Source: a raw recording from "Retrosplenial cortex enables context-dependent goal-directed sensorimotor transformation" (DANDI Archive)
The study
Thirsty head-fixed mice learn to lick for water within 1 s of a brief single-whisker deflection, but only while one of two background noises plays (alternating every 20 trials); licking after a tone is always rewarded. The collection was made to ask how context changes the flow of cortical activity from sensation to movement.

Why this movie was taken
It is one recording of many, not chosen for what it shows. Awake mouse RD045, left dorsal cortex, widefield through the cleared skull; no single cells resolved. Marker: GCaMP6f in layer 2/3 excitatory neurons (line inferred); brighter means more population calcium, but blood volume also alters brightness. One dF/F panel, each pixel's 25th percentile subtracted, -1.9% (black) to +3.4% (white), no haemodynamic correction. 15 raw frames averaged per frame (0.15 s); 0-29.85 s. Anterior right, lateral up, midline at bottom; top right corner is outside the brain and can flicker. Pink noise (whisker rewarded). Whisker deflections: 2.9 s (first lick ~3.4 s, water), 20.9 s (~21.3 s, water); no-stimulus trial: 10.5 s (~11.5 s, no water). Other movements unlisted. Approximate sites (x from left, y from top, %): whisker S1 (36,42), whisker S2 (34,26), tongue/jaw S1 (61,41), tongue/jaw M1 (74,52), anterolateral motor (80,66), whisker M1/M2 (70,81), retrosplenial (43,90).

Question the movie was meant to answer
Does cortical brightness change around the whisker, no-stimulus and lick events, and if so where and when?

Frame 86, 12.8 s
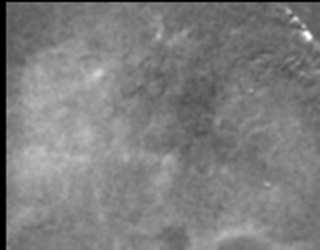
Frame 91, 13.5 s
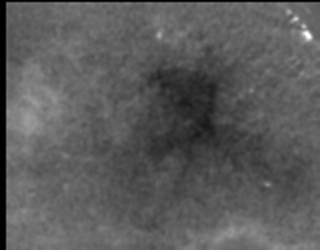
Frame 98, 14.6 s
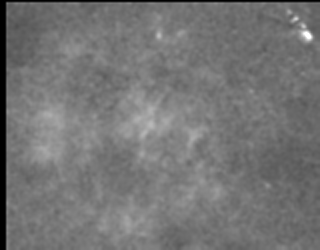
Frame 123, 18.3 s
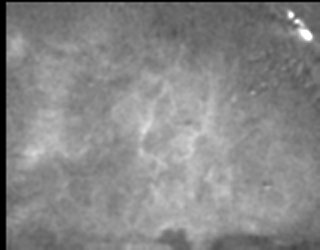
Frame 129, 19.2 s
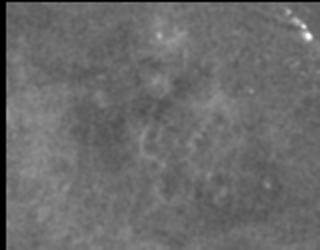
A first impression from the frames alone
Vascular darkening follows licking better than it follows burst size. Seen: large dark trees follow the two rewarded licks (5.1-5.8 s, 23.4-24.6 s) and a weaker, more diffuse darkening follows the unrewarded lick (13.2-13.5 s). No dark tree is visible after the 10.2 s burst (vessels still bright at 10.9 s) or after the widest activation at 27.2 s (none at 28.1-28.9 s), although both exceed the display scale. Inference: drinking, lick duration, arousal or neuromodulators may gate dilation, or the vessels were in a constricting phase or still recovering when the other bursts came. The notes flag the 27.2 s case but not the 10.2 s case or the rewarded/unrewarded ordering.

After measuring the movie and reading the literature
Brain vessels darken after licking, not every burst
In one 30-second clip from one mouse, surface vessels over sensorimotor cortex darkened for seconds after all three licks but after none of four bursts of cortical brightness without a lick; other clips show exceptions and show that water is not needed.

In this clip, dark vessel trees follow 3 of 3 licks and 0 of 4 bursts without a lick. With motion fitted jointly, the vessel pattern reaches 0.75 and 1.02 after rewarded licks and 0.40 after the unrewarded one, is near zero at 10.2 s, and only decays through 27.2 s. Masks from one lick alone agree. Branch profiles are symmetric troughs, unlike the bipolar edges of real jerks, so image shift does not explain them. Averaging and baseline subtraction cannot draw branched trees lasting seconds, though clipping hides their full depth.

The decisive tests could not be run: no lick counts, pupil, face video, reflectance channel or raw image. Dilation, arterial identity and cause are inferred.

Burst size alone does not account for the difference in central cortex: peaks are 3.3 at lick 1 and 3.3 at 27.2 s. The match is incomplete: whisker-motor activity was greater at licks, and whisker S1 was greater at lick 3. Activity hidden by blood or carried by unlabelled cells remains possible. Small dips also follow some bursts without licks.

Here image motion predicts vessel contrast across halves (R2 0.67, 0.73) better than calcium (0.13, -0.15). The same holds in both RD055 clips, but motion fails in GFP, the no-lick clip and half of RD039, and kernel delays were chosen on whole clips. A 15.6 s twitch of similar image shift to the catch lick gave almost no tree, and RD055 darkened strongly with little motion. Movement vigour alone is therefore not a sufficient account.

Elsewhere, 5 of 7 testable licks gave strong drops. Unrewarded licks gave 0.87, 0.99, 0.92 and -0.07, overlapping rewarded values (0.27-0.83; p=0.55), so water is not necessary and the reward ordering rests on 2 vs 1 licks. RD039's largest drop had no listed lick. Trees appeared after 2 of 3 licks in GFP, though mask measurements there were weak. The same mouse without licks showed 0 of 8 strong drops. Pooled, strong drops follow 7 of 10 lick bursts and 1 of 26 others, but the within-movie test is not significant (p=0.052).

Lick association is supported for these clips; water gating is not; movement or arousal is the leading, unproven cause. Incomplete recovery could help at 27.2 s, less so at 10.2 or 18.3 s. I found no vessel analysis in the source paper. Movement-linked haemodynamics and blood effects on GFP are known, so this is a new example of a known kind, and a warning about reading post-lick brightness as neuronal.

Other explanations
1. Water gates dilation (about 10%). For: main clip, 2 vs 1. Against: unrewarded licks 0.87 (RD055), 0.99, 0.92 (RD039), -0.07 (RD055) and 0.29 (main); rewarded 0.83, 0.27, 0.81 (RD055) and 0.70, 0.82 (main); p=0.55, n=5+5, not independent. Drinking duration untested.
2. Neuronal: sustained firing during licking hidden by blood absorption and motion, unlabelled cells, or stronger whisker-area activity at lick 3. Not excluded; about 35% contributes. The measured calcium is itself contaminated by blood.
3. Recovery or refractoriness. For: vessels 0.18 from rest before 27.2 s. Against: the 8.4-10.8 s plateau and 18.3 s burst began near rest and gave no tree. About 20% contributes at 27.2 s.
4. Image shift or defocus makes the trees (about 3%). Against: symmetric profiles; strong at motion -0.01 at 24.6 s.
5. Systemic pressure or venous effects: draining vessels change after licks in GFP; not excluded.
6. Window too short after 27.2 s (about 3%): 2.6 s remained; lick trees peaked 1.2-2.3 s after the calcium peak.

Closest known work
Nearest opened: PMC8802326. Same: facial and body motions drive much spontaneous haemodynamics in awake head-fixed mice. Differs: a guide, no lick-by-burst comparison. Left as new: only one clip's contrast of similar central calcium bursts with and without a lick.
PMC12119086 (opened): GFP changes from blood occlusion at locomotion; names chewing and licking among the strongest causes of brain movement. Differs: visuomotor task, no lick-related dilation against calcium.
PMC9010417 (opened): locomotion enlarges whisker-evoked haemodynamics, adding roughly linearly. No neural measure.
PMC10592480 (opened): simultaneous calcium and haemodynamics; haemodynamics also vary at rest with little movement, which counts against movement as the only driver.
PMC7556878 (opened but only references returned; abstract): locomotion drives arterial dilation.
Abstracts only: PMC11209646 (arousal coupled differently to voltage and haemodynamics), PMC4922613 (local and global haemodynamics); PMC6493772 (reward-modulated haemodynamics, monkey V1).

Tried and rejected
- Processing as the cause: 15-frame averaging (0.15 s) can blur single licks and understate motion but cannot create branched trees lasting seconds; the percentile baseline shifts vessel brightness, not event order; black clipping hides depth. The 30 s excerpt is the real limit: 3 licks, so the reward order could be chance.
- Trees elsewhere after 27.2 s: darkest 2% of local pixels -0.23, vs -0.50 and -0.58 for rewarded licks, -0.34 catch, about -0.15 quiet. So some faint local darkening is present, not tree-shaped by map correlation.
- Pooled 36 bursts, five GCaMP movies: drop >=0.5 after 7 of 10 lick bursts vs 1 of 26 without; medians 0.815 vs 0.16, p=0.004; stratified permutation p=0.052, not significant. Amplitude p=0.47, area p=0.63. The table was transcribed by hand: overlapping peaks merged, and some left out, including the 10.2 s burst (window overlaps the catch lick; drop 0.47 by then) and RD055 12.9 s (0.59, 2.4 s after an unrewarded lick). Masks in four of these movies came from their own darkest frames, favouring large events.
- No-lick bursts with moderate drops: RD055 0.41, 0.45, 0.44; RD039 0.49.
- GFP drops: 0.26, 0.06, 0.31 near licks, but 0.31 also near 17-18 s away from licks.

